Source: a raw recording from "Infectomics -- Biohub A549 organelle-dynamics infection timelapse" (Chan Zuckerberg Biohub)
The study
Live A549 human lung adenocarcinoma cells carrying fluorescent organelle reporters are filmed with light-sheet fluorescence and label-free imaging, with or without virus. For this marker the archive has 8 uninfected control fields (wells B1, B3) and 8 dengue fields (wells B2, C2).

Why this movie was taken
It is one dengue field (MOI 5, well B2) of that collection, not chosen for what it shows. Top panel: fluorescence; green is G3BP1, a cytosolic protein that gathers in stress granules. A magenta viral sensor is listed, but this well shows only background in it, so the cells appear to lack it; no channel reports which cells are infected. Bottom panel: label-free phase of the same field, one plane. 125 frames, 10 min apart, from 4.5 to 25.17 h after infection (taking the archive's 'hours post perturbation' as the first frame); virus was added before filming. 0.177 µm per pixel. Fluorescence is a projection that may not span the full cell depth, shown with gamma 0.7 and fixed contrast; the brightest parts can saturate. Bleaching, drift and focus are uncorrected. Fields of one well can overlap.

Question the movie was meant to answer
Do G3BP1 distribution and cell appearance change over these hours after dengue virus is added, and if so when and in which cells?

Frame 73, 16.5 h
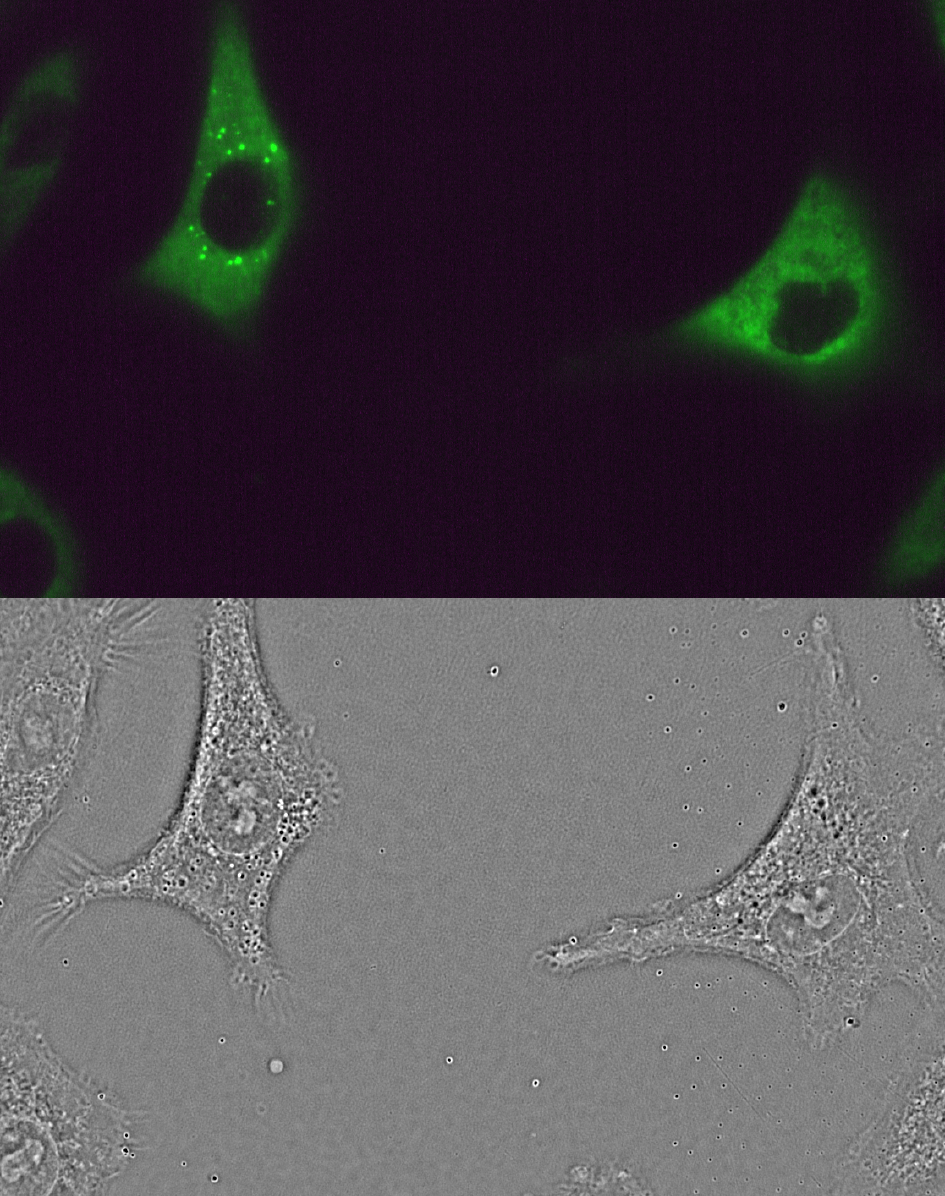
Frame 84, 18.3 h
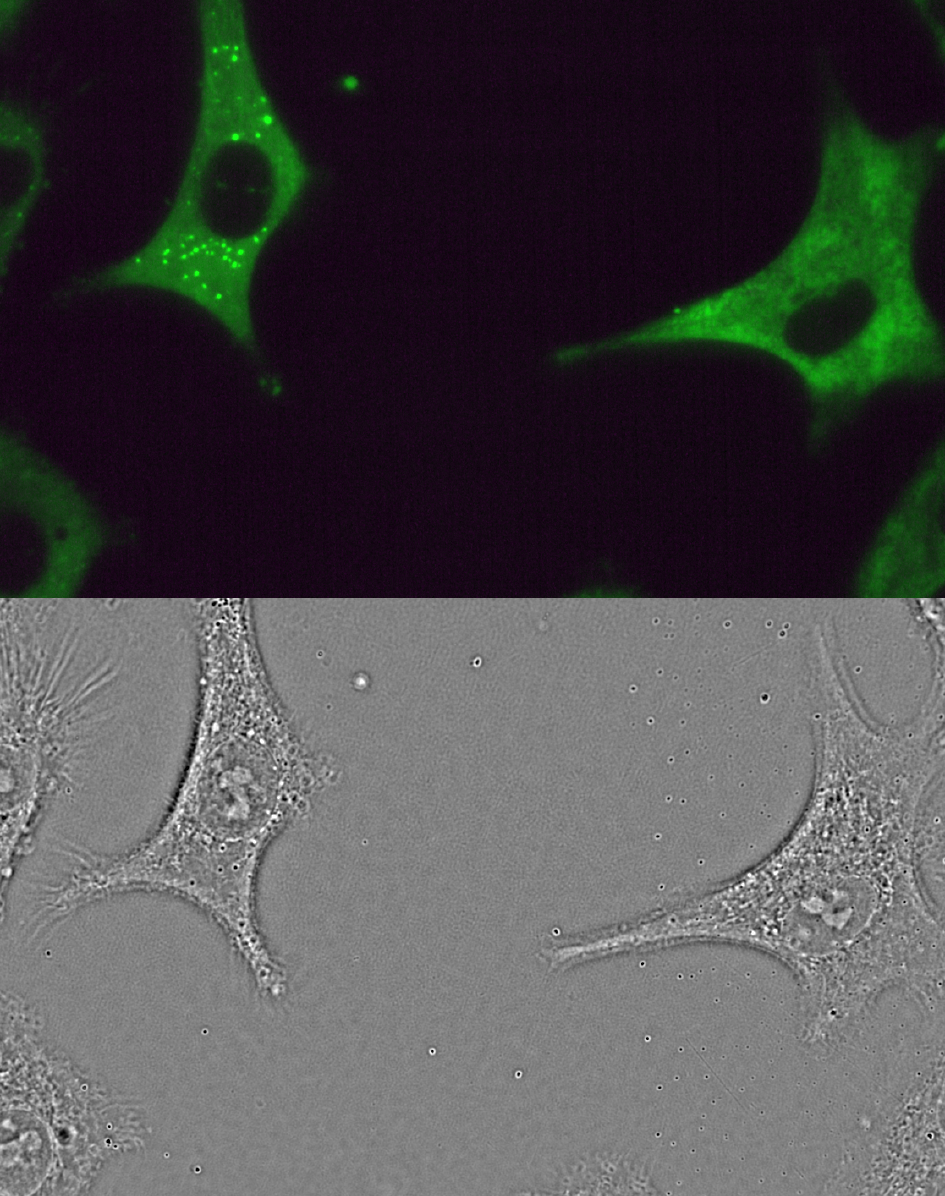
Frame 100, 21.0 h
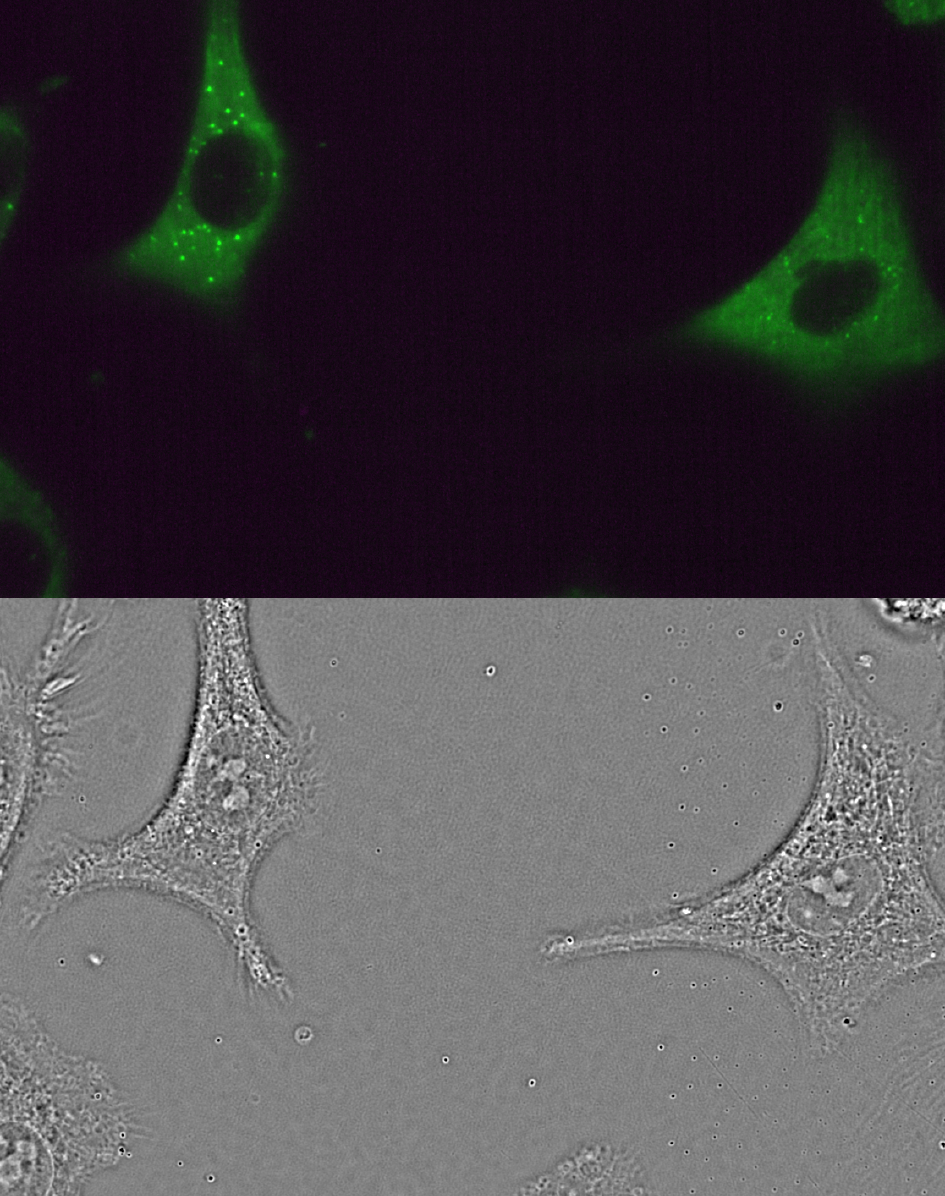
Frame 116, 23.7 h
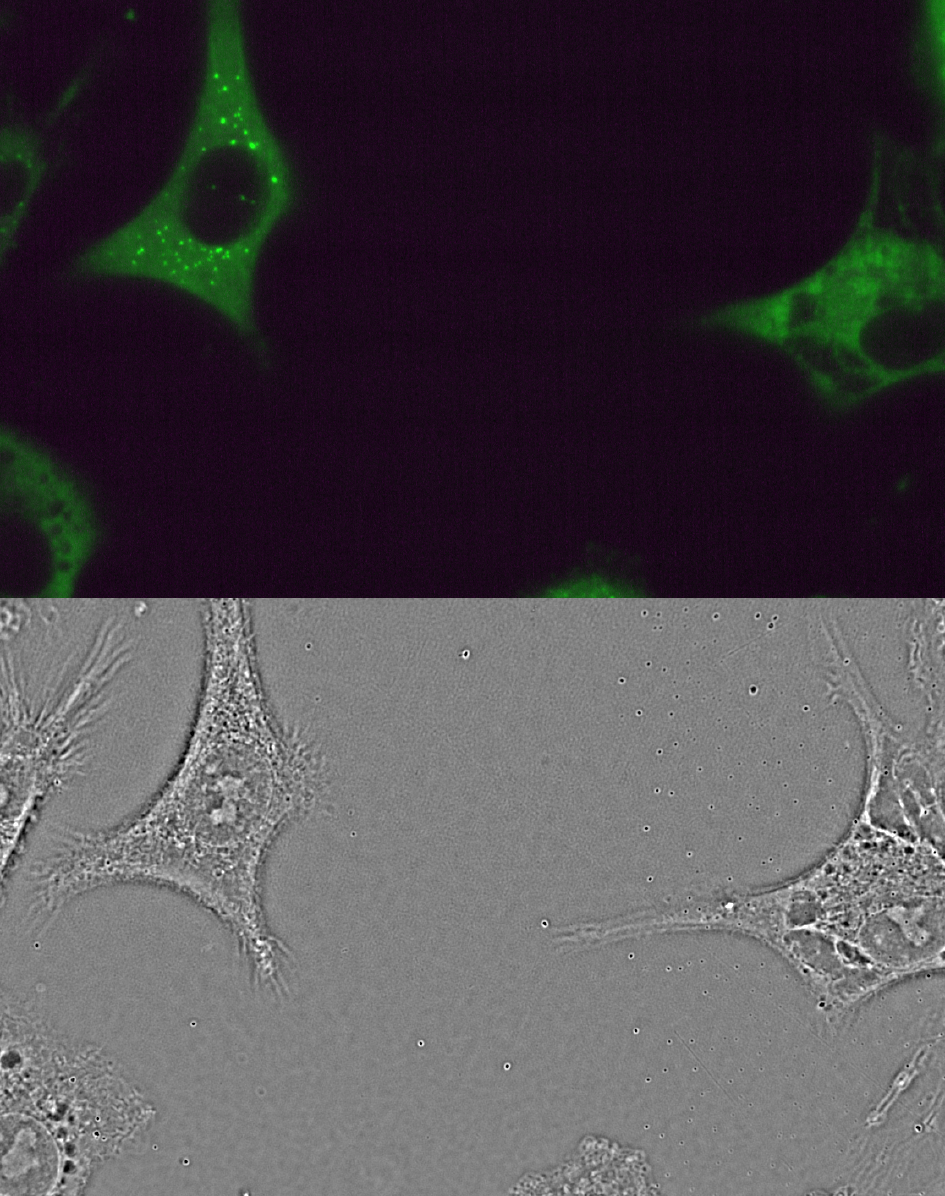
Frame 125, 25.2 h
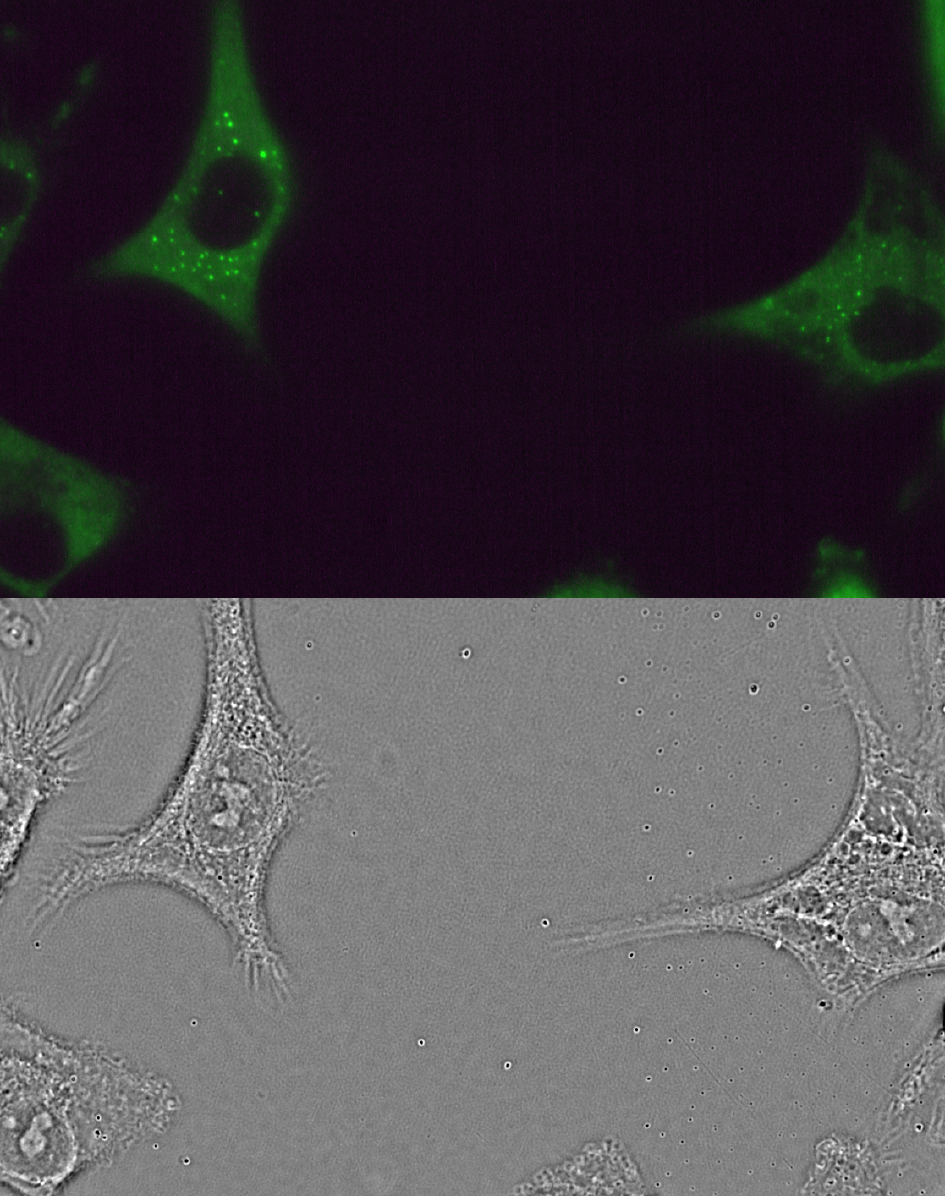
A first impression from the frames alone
Granules dissolve as the cytoplasm vacuolates, then re-form as the clefts shrink. Seen: many small G3BP1 foci appear at about 18.8 h, coarsen by 20.3 h and are few by 22.2 h. G3BP1-excluding clefts then enlarge, to about 23.3 h. A fresh set of small foci appears at 24.3-24.5 h while the clefts become smaller. The new foci sit mostly in the dense cytoplasm between the nucleus and the arm, with few in the vacuolated part. Known: stress-granule cycling through eIF2alpha dephosphorylation has been described in hepatitis C infection. Inference: the alternation with a reversible swelling of an internal compartment is not explained by that cycle alone. ER dilation when protein synthesis resumes, endolysosomal swelling or a water/volume change could link the two. This is one cell and one cycle, so coincidence remains possible.

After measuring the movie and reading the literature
Granules vanish and return; vacuole link not supported
In one cell of a dengue-treated well, stress-granule-like spots appeared within ten minutes, faded, and reappeared 5.7 hours after they first formed, while clear spaces swelled and shrank in between; one other cell repeated the spot cycle with no visible spaces, so the spaces do not seem to be needed.

What could not be tested comes first. There are no z-stacks, infection stain, translation reporter or compartment label, and the full event was seen in one cell, once. The lag correlation over many cells, which a link would need, was not run.

The observed sequence is real in that cell. G3BP1 is diffuse at 18.67 h; ten minutes later 25 bright foci fill the cytoplasm. They hold until about 20.5 h, decline, and number 1-5 from 22.3 to 24.3 h. At 24.5 h there are 29. A neighbour keeps 19-33 foci in the same frames, and the cell is as sharp at 23.7-24.2 h, with 3-4 foci, as when it had many. Its exit from the field does not account for the gap. A looser detector leaves more peaks in the trough, which I read as strands and texture, so 'few' is shown and 'none' is not. Because only a projection exists, foci at a missed depth remain possible, at about 5%. Coarsening is not supported.

Clefts exclude G3BP1 and are visible in phase. They rise above noise at about 22 h, peak at 23.8 h and fall to a third by 25.2 h. Foci loss begins before them. Whether clefts shrink before the second burst is within the measurement error.

A necessary link is not supported, on few, hand-picked cells. In another field of the same well one cell lost its foci and regained them (0 to 9 in one interval) with no visible clefts, while its neighbour gained foci in the same frames, which rules out a focus fault; that cell later blebbed. The neighbour itself burst, faded and regained foci without clefts, but sharpness fell and recovered in step, so only its first onset counts. In the main movie one cell held foci throughout without clefts, and another grew and shrank clefts with 0-1 foci, though it lies mostly outside the field. Two cells reversing their clefts near 24 h leaves room for a shared outside influence.

My reading is stress-granule cycling plus an unrelated reversible vacuolation (about 75% that no necessary link exists). Repeated granule assembly is known from hepatitis C, as a review I opened summarises; the original was unavailable. The dataset has no paper and its record is silent. Virus as the cause is untested: one uninfected control cell, the only one tracked, also gained counted foci late. What is left as new is a coincidence in one cell, worth a count across all fields.

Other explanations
1. Causal link (translation resumes, ER dilates, stress signalling returns): about 15%. For: foci loss precedes clefts and foci return while clefts are below peak. Against: one secure cycle with no visible clefts; persistent foci without clefts. These do not exclude a link in a subset of cells; order at the second burst is unresolved.
2. Shared outside driver (osmotic, volume, medium): about 10%. For: two vacuolating cells in the main field both reverse near 24 h (right measured; lower-left by eye). Against: the left cell's foci stay constant.
3. Foci hidden at another depth in the right cell at 22-24 h: about 5%, not excludable from a projection. For: projection may miss depth; gradient jumps at f121; a check loose counts. Against: f116-f119 as sharp as frames with many foci; steady neighbour.
4. Cause other than virus (light, medium, reporter, bystander signalling): open. An uninfected control cell rose from mostly 0-7 to 16-21 counted foci at f114-f115, then 6-17; by eye some are bright patches rather than round granules.

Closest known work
Nearest opened: PMC4996823 (review, passages read). It summarises Ruggieri et al. 2012: in HCV-infected, interferon-alpha-treated Huh7 cells, stress granules assemble and disassemble with repressed and active translation phases, GADD34 countering eIF2alpha phosphorylation. Same: live, repeated granule assembly/disassembly. Differs: A549, dengue-treated well, infection status and translation unknown, and clefts in one cell.
PMC3873964 (Ruggieri original): tried, not in the open collection; whether it includes dengue is unchecked.
Not opened, abstracts only: PMC5225315 (DENV/ZIKV repress translation uncoupled from stress responses); PMC8976915 (bystander cells form granule-like structures); PMC2045667 (DENV unfolded protein response in A549); PMC7508361 (Zika, caspase-independent death in myoblasts).
What is left as new: only that the granule-poor interval coincided with reversible clefts, in one cell; I found no paper on that in few searches.

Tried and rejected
A check returned nothing. A check's peak counter picked up texture and cleft edges and was replaced by; its contrary counts are reported above. A check's bottom-hat cleft measure counted gaps between foci as clefts (227 um2 at f87, where none are visible) and was replaced by a check. A check's tracking of B_2_000000 jumped between cells and is not used for that field; fixed boxes in a check were. From my first draft I withdraw: that both onsets of the B_2_000000 upper cell are clear, that clefts were shown to shrink before the second burst, and a general '4-6 h abrupt' cycle.

